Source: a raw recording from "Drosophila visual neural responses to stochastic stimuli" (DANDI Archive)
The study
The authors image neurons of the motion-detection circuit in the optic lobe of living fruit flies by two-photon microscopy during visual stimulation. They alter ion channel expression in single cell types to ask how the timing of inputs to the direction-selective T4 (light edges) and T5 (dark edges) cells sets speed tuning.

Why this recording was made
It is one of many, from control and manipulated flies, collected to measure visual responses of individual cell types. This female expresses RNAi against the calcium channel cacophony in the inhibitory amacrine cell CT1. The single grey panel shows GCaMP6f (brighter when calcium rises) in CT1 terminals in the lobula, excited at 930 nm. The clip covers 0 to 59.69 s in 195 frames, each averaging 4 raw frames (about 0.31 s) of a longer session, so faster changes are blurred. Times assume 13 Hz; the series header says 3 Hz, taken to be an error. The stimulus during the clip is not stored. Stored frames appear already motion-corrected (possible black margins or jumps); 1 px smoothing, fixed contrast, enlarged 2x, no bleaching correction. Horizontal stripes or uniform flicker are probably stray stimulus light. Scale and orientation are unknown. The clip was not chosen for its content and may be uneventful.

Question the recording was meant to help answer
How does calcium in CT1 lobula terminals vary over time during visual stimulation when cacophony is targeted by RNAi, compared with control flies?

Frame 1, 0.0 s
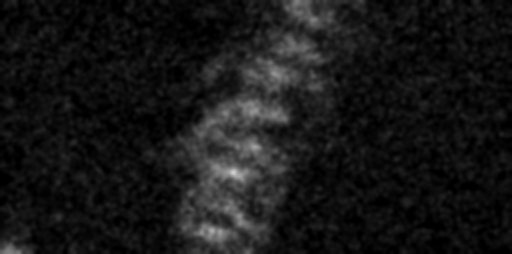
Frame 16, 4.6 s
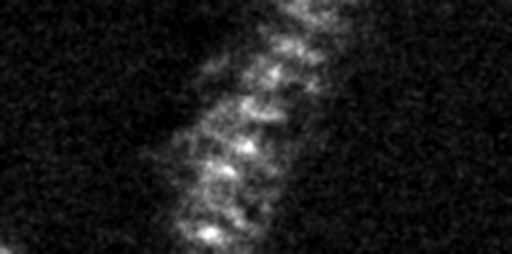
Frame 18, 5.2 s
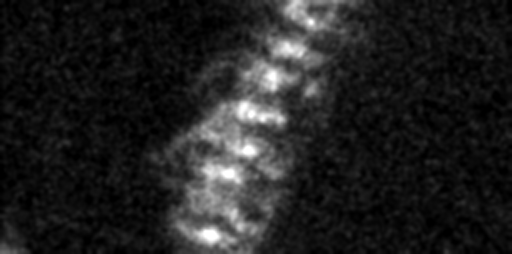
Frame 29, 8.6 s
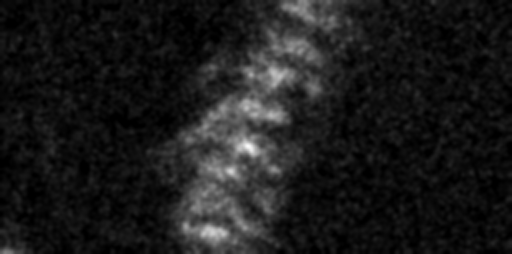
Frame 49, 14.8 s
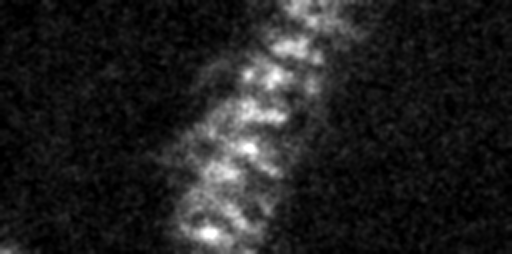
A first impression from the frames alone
Terminals thought to be electrically isolated rise and fall almost as one unit, unlike the one usable control mentioned in the notes. Seen: at every major rise, lower, mid-row and upper terminals brighten within a few frames. The notes put shared variation at about 90% here, against largely independent fluctuation in a single dim control recording. Known: CT1's thin neurites are modelled and measured as isolating columns, and CT1 is inhibitory. Inference: besides a wide stimulus, cacophony loss could weaken CT1's GABA release and disinhibit shared inputs, other channels could be upregulated and support spreading depolarization, or a neuromodulator could act on the whole cell. Loss of compartmentalization would be a consequence of the knockdown that response amplitude alone would miss.

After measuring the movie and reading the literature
CT1 terminals brighten together; isolation loss unproven
In one-minute clips from four of four flies with a calcium channel knocked down in the giant visual cell CT1, most imaged terminals brighten together for seconds at a time, but a shared input explains this at least as well as lost isolation, and the two control clips are too dim to prove a difference.

CT1 is a single inhibitory amacrine cell serving the whole visual field. Its lobula terminals are thought to work column by column; published recordings show them answering an OFF bar over about 5 degrees. The tests that would show lost isolation, a single-column stimulus or correlations after removing a known stimulus, cannot be run on these files. Cause is therefore untested.

The synchrony is real in the main fly. Eighteen terminals correlate at 0.89 after smoothing, without decline over distance, and 18 of 18 take part in 6 of 6 large rises, the two ends differing by less than a frame. Motion, saturation and laser changes do not account for it. It is less than perfect unity: terminal amplitudes vary between events, and removing local surround lowers the correlation to 0.65. Frame averaging hides faster independent activity but could not make rises lasting seconds.

Shared rises occur in 4 of 4 RNAi clips, with 53-95% of terminals taking part in the other three. Neither of two control clips shows one. A check of my own control regions weakened the contrast: some lay off the row, and on-row terminals in one control correlate at 0.28, within the range of RNAi flies outside their events (0.25-0.48). Corrected for noise, control correlations are 0.73 and 0.62, so independent activity in controls is not shown. Control terminals stand only 1.8 and 3.7 times above background, against 7.8-12.0 in RNAi clips. What survives is a difference in large rises, which an injection test says should have been visible, unless diluted.

Terminals that receive the same input would move together even if isolated. Stray light shows that visual stimulation was probably running, and the row follows a 10 s cycle clearly in one fly. Wide-field Tm9 input could do the same. Against a stimulus alone, row signals do not match between flies, and the main fly and one control share a stray-light sequence (p=0.01) while only the main fly shows large rises. Internal state is thus at least as likely; shared gain across fly visual channels, weakly linked to walking, is published. In one RNAi fly the clear rise coincides with a brain shift.

I put shared drive at about 85% and lost compartmentalization at about 5%. One minute per fly at different session times, and two poor controls, cannot show that RNAi causes the rises. The source paper could not be read; its record does not mention terminal synchrony.

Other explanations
1. Loss of CT1 compartmentalization by cacophony RNAi, about 5%. For: large rises 4/4 RNAi, 0/2 control, including one pair with matching stray light. Against: shared drive gives the same synchrony; outside rises RNAi (0.25-0.48) and one control (0.28) overlap; event profiles vary (r 0.53 main, 0.17 other3; other2 0.95); removing a calcium channel would not obviously increase coupling (inference). Not tested: 0.31 s sampling cannot resolve electrical spread.
2. RNAi raises gain or disinhibits shared input while terminals stay isolated: a sub-case of shared drive, 15-20%. Same genotype counts for it; unmatched brightness, plane and session time against.
3. The RNAi/control contrast is recording quality or session period: likely for part of it. Terminal-to-background 1.8 and 3.7 versus 7.8-12.0, low signal variance, stripes. Against: injection test, unless dF/F is diluted by non-indicator light.
4. Motion, focus, laser, stray light: about 4% for main. Less secure in other5: a brain shift accompanies its one clear rise at frames 98-105, its corner object rises too (r=0.40) and its ends differ by 1.5 frames. It may mark fly movement.
5. Averaging and excerpting. Averaging 4 raw frames, 1 px smoothing and my 1.5-frame smoothing raise r and hide fast independent activity (main 0.89 smoothed, 0.80 raw, 0.48 for fast components), but cannot create rises of seconds. One minute of about 15 per fly, at different session times, could by chance produce the 4/4 versus 0/2 split.

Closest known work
Nearest: PMC8371135 (opened). CT1 lobula terminals with GCaMP6f answer OFF bars over about 5 degrees, consistent with compartmentalization; Tm9 ON fields range 8-71.5 degrees; an octopamine agonist sharpens Tm9. Same cell, indicator and layer. Left as new: seconds-long shared rises in cacophony-RNAi CT1; no RNAi or between-terminal correlation in the passages read.
PMC9651947 (opened): variability across fly visual projection neurons dominated by one shared gain, weakly tied to walking. Same kind of shared fluctuation; different cells, across cell types rather than within one cell.
PMC13643278 (opened): calls CT1 a large compartmentalized neuron and suggests potassium channels could isolate compartments; no CT1 cacophony test in the passages read.
The original CT1 compartmentalization paper was searched for and not found, so not opened.

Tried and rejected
Travelling wave: rho with position mostly negative in main (-0.67 to 0.20), inconsistent elsewhere, sub-frame lag in main. Motion trigger: no in main. Stray light causing the row signal: stripe strength is opposite in main, other2 and other3 (-0.27, -0.43, -0.44), weakly positive in other5 (0.21). Stimulus from stray light: a 10 s cycle in four movies, none usable in main or other6. First control ROI set: replaced because partly off-row. Noise correction of frame differences in a check gave meaningless values and is not used.

